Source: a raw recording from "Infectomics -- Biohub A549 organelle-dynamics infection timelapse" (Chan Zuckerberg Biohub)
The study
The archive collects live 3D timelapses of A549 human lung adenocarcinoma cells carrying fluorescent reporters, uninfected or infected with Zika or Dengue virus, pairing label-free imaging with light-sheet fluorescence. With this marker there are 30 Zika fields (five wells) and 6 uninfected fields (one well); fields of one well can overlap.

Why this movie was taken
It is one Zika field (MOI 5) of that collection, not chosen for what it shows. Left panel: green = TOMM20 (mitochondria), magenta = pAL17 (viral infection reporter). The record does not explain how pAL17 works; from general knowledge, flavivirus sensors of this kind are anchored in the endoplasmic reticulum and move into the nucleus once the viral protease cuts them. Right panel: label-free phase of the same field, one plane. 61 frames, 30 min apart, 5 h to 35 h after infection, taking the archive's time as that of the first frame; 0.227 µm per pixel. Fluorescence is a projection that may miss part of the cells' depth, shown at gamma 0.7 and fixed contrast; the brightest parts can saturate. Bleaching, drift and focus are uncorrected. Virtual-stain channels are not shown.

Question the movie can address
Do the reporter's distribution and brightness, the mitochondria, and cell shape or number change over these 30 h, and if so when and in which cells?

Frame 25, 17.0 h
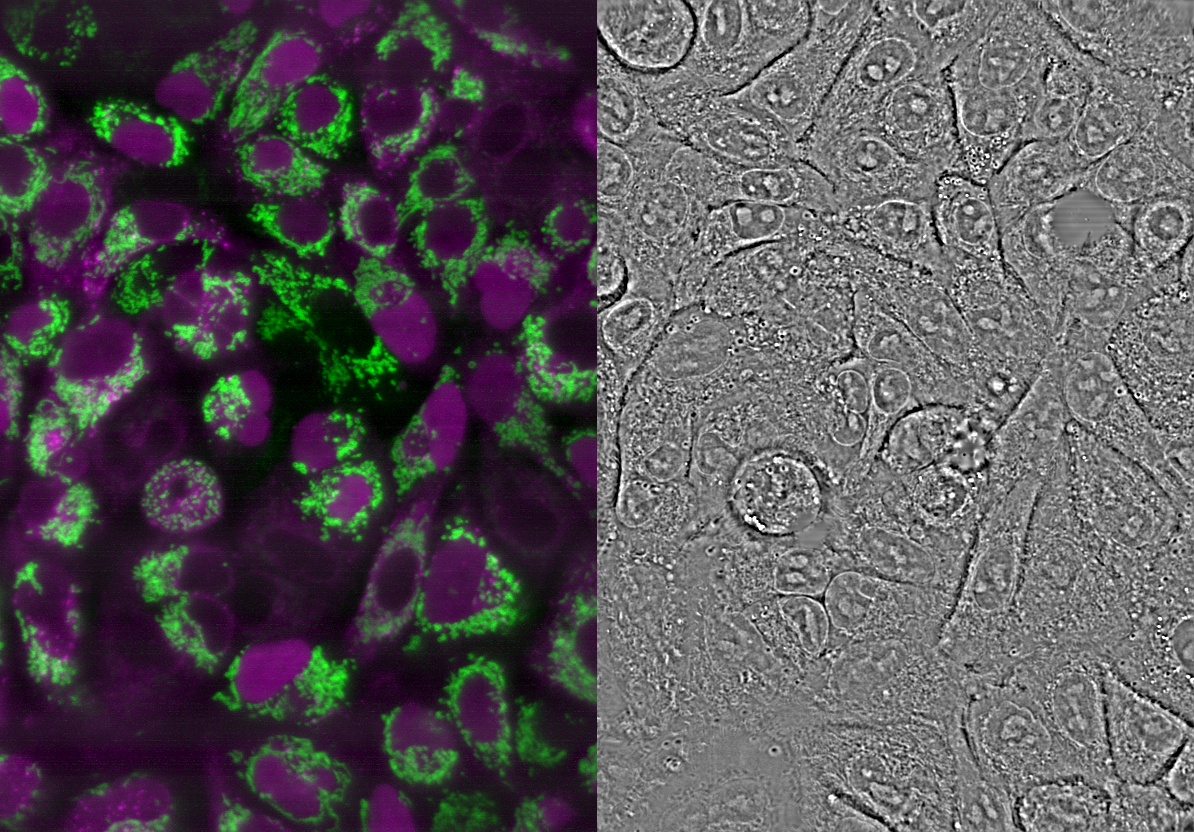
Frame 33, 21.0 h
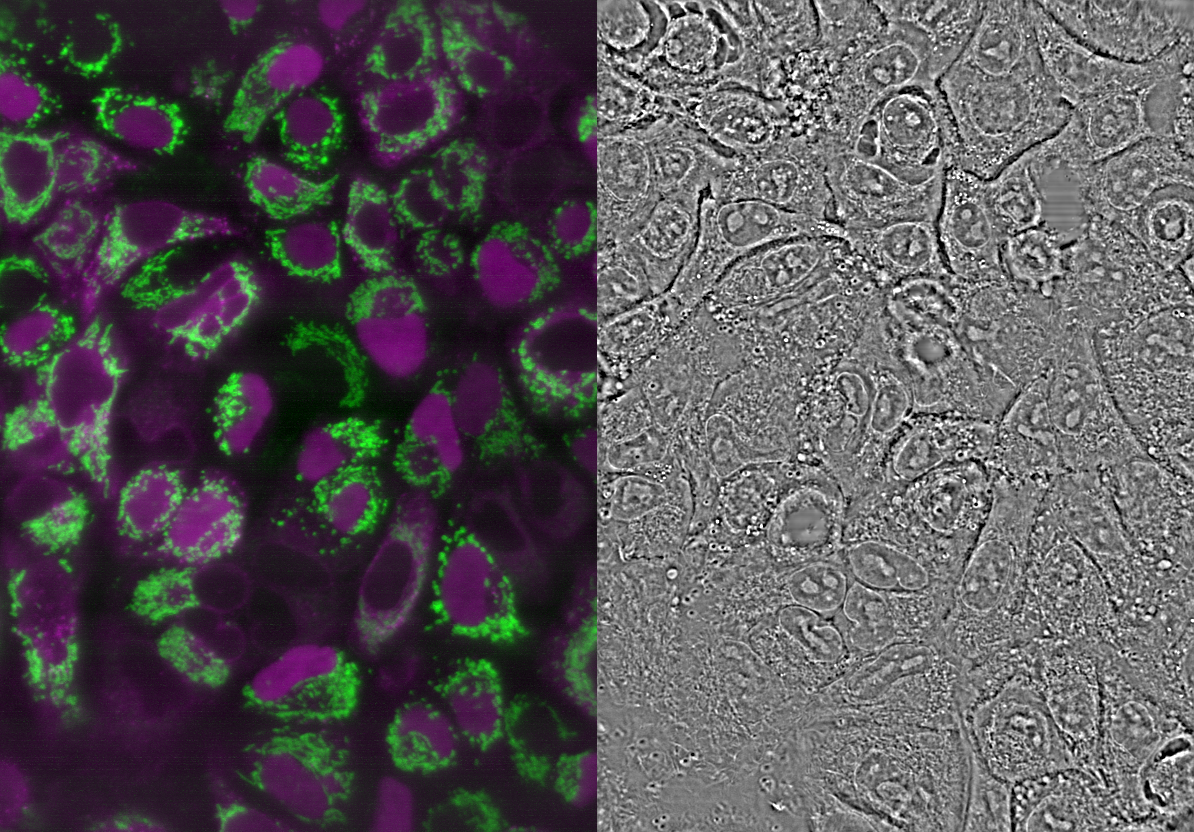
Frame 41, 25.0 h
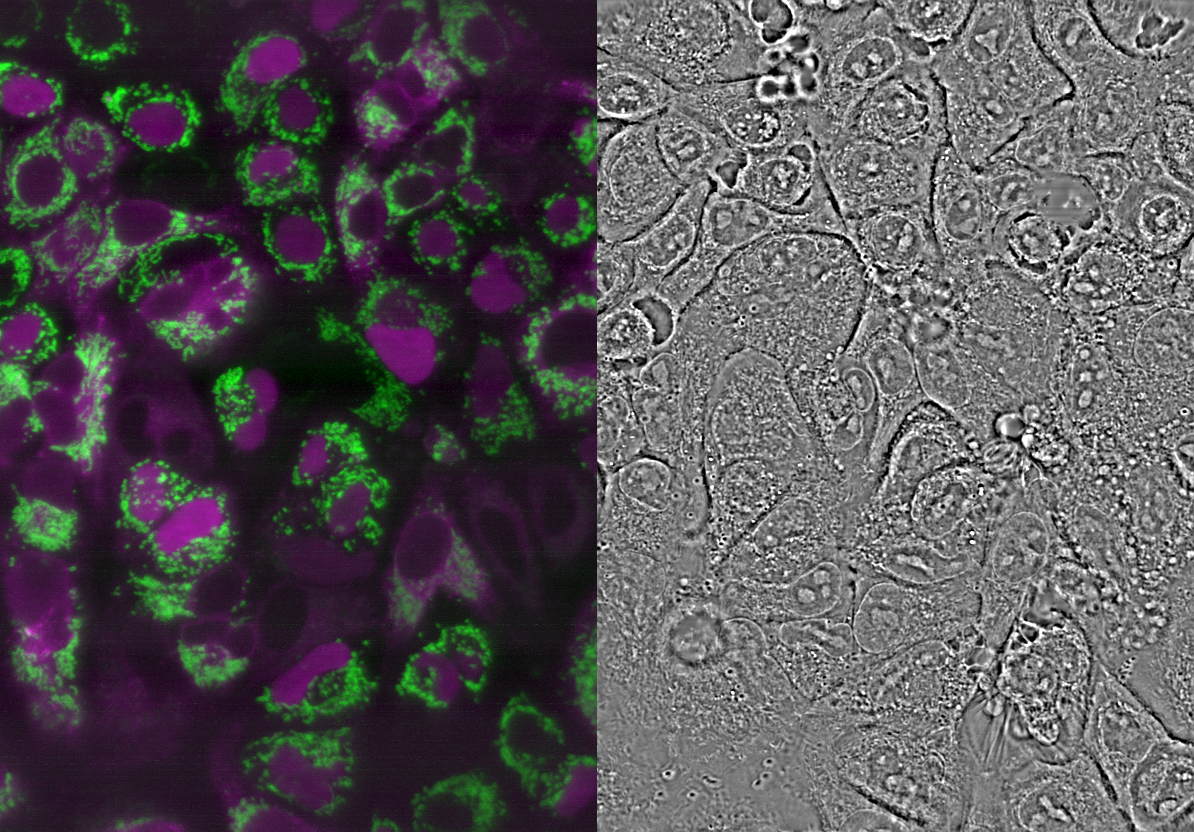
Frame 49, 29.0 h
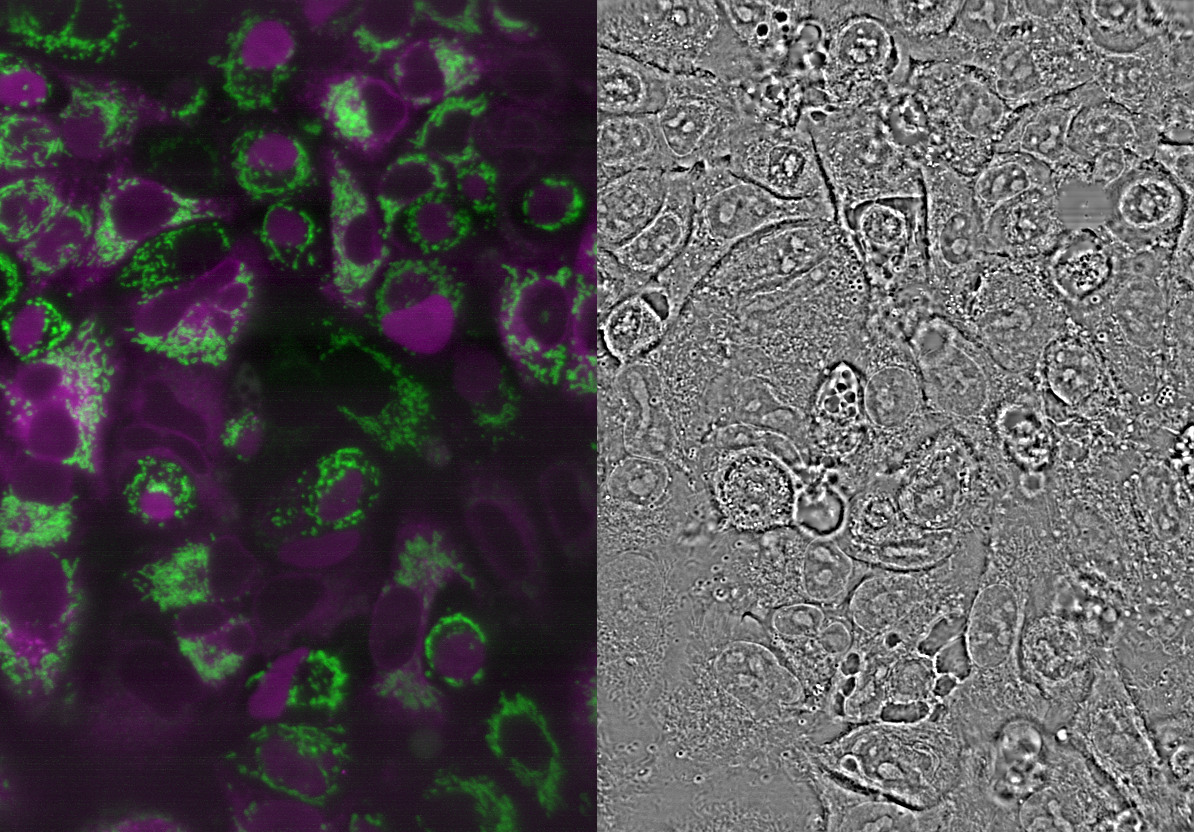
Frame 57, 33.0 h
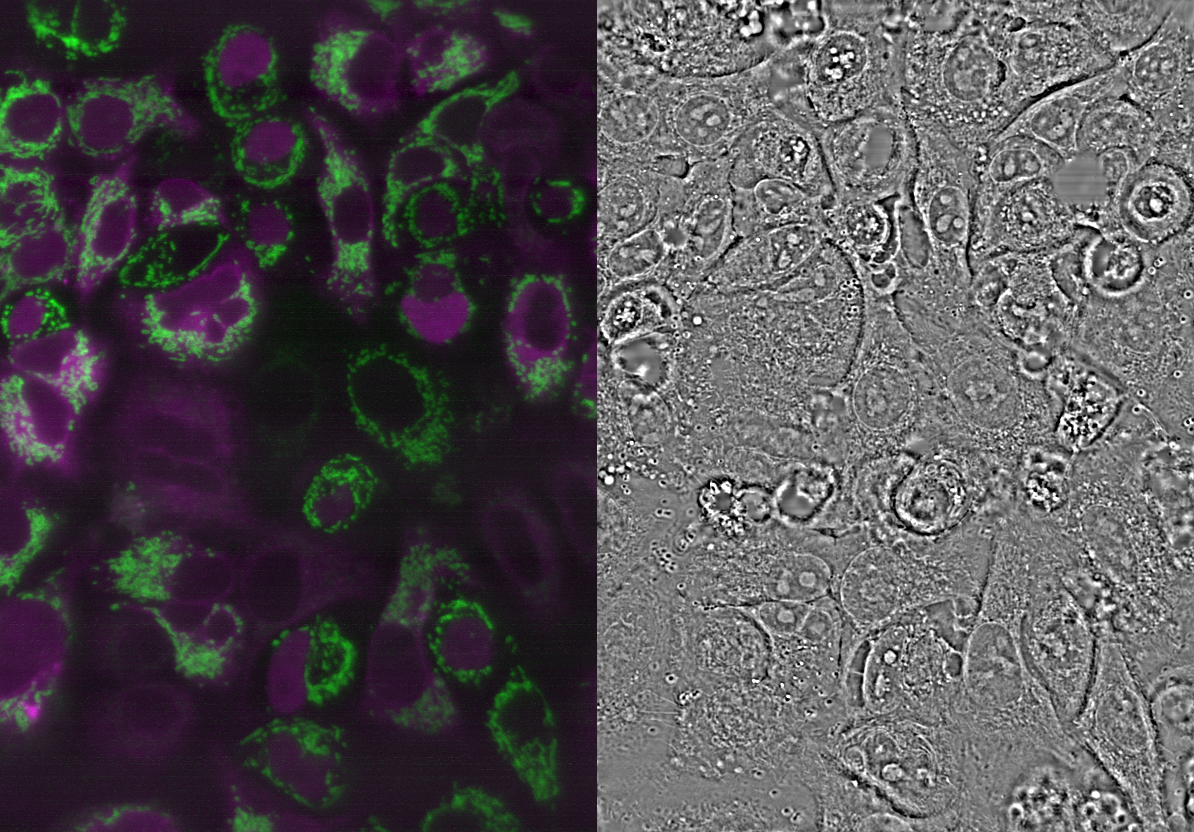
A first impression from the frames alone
Strong reporters build a round, mitochondria-ringed compartment against a flattened nucleus, and one such cell keeps it for about 18 h. Frames: TOMM20 forms a near-circular cap or ring around a mitochondria-poor core approaching nuclear size, and the bright nucleus has a flat or concave face exactly where it meets that core. In the clearest cell this lasts from about 17 h to 35 h without collapse. Two other strong reporters show the same ring-plus-nucleus arrangement, while reporter-weak neighbours mostly have mitochondria evenly around a convex nucleus. Unlike the two-lobed cell in my notes, this cell showed no rounding in the frames sampled, so faulty mitosis explains it less well. Established: flaviviruses gather remodelled ER into juxtanuclear replication areas. Inference: the core is a viral membrane compartment that pushes mitochondria outward and dents the nucleus. A large centrosome/Golgi area is the main alternative.

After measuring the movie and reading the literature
Round mitochondria-ringed body beside some reporter-bright nuclei
In 7 of 20 strongly reporting cells in Zika-exposed wells, a round zone mostly free of mitochondria sits against a flattened or hollowed nucleus, resembling the known Zika replication compartment.

The test that would identify the core, staining for viral RNA, NS3, ER and Golgi, cannot be run on these data. Nor can strong reporters be matched to controls: no uninfected object reached the contrast used. What follows is morphology with an inferred cause.

Zika condenses the endoplasmic reticulum beside the nucleus into a compartment where it copies its genome. The reader suggested that mitochondria-ringed cores beside flattened nuclei are this compartment. In the clearest cell the core is real and lasts from 17 h to 35 h. Phase shows a granular body without nucleoli, so it is not a second nucleus. It widens from about 6-7 um at 17-19 h to about 9-10 um, and holds 15-28% of the ring's mitochondrial signal. The nucleus is mainly flat at first and clearly concave only from about 31 h, as it shrinks. Reporter in the core falls rather than builds up. The low cell repeats the motif; the third named cell is weak.

The motif is not general. At 27 h, 7 of 20 displayed strong reporters, from four Zika wells, show it clearly, 5 partly and 8 not (unblinded). An automated finder gave a core of at least 6.5 um in 10 of 21 strong objects, 4 of 24 weaker Zika objects and 0 of 10 uninfected objects; it misses one clear cell and fires on two cells without the motif. Shuffled tiles, scored leniently, gave 11 in 24 Zika and 0 in 12 uninfected tiles. All controls come from one well. Uninfected nuclei can be flat against mitochondrial caps, and one uninfected cell made a small reporter-rich spot before dividing.

The best explanation, about 80%, is the known replication compartment at the centrosome/Golgi site; an aggresome may be the same body under another name. Whether it pushes on the nucleus is untested. The projection could exaggerate exclusion and denting, but not easily a core that travels with its nucleus for 18 h and appears in phase.

The record has no paper. The nearest known result is a juxtanuclear Zika viroplasm with a bean-shaped nucleus, with live growth shown elsewhere and mitochondria clustering with replication sites in A549 cells, shown for West Nile virus. What remains new is small: a live mitochondrial view. The order (reporter first, core next) and the long plateau are measured in one cell; an attempt to extend the order to six more cells was inconclusive.

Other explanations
1. Enlarged Golgi/centrosome area alone, about 12%. For: one uninfected cell made a reporter-rich mitochondria-poor spot, about 4 um by eye, at about 27-33 h before dividing; uninfected nuclei often have flat faces against mitochondrial caps. Against: 0 of 10 uninfected objects had a core of 6.5 um. It overlaps the main reading, because the viroplasm forms around these organelles.
2. Aggresome: reported as the clustering route of replication vesicles in A549; not separable here.
3. Second nucleus or failed mitosis, about 3% in cell A: no nucleoli in the core, no rounding before it in sampled frames. Not excluded for multilobed cells elsewhere.
4. Overlap or projection, about 4%: see tried_and_rejected.
5. Stress or cell shrinkage: may explain the late concavity in cell A, not the core seen about 14 h earlier.

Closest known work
Nearest: PMC8699624 (opened). Zika condenses ER into one juxtanuclear toroidal or spherical viroplasm (79% of infected SNB19 cells at 24 h), with the nucleus typically distorted into a concave bean-like shape beside it (text citing Figure 1 and Movie S1; figure not seen). Same: place, timing, nuclear shape. Differs: astrocytoma line, ER and viral stains; no mitochondria in the passages read.
PMC10754076 (opened): live HeLa imaging of Zika main replication compartments, 50-300 um2, rising from 16 hpi, over 80% of infected cells at 32 hpi. No mitochondrial ring or nuclear dent in passages read.
PMC13288479 (opened): A549; replication vesicles cluster at the MTOC in a vimentin cage; mitochondria condense and colocalise with them (shown for West Nile). Differs: fixed cells, colocalisation rather than exclusion.
PMC13517270 (opened): NS3 alone makes a similar body; toroids depend on strain.
PMC9640912 (opened): ER-anchored protease reporter, dengue time-lapse, ER expansion.
PMC5340982: tried, not available.
Left as new: a live mitochondrial view of the core clearing and lasting in single cells.

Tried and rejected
Artefacts: the projection can overlay structures at different depths, and may miss part of the cell, so apparent exclusion of mitochondria and the dent could be exaggerated. It is unlikely to make cell A's core, which stays with its nucleus for 18 h and has its own outline in single-plane phase. No averaging over frames was used. Bleaching or fading is uncorrected, so the falling core pAL17 cannot be read as biology. 
Fan-profile measure: axis missed the core, replaced. First script failed. Nuclear masks at 11-12 h leaked. Flatness alone rejected as a sign of infection. Third named cell not accepted. Tile 2 scored a small reporter-filled spot; without it tiles are 10 against 0. 
Order of events in six more cells: fixed crops let several cells drift in late, so the order was not measured; no count is claimed. One further strong object (well B3) was not displayed for scoring (finder 7.3 um).

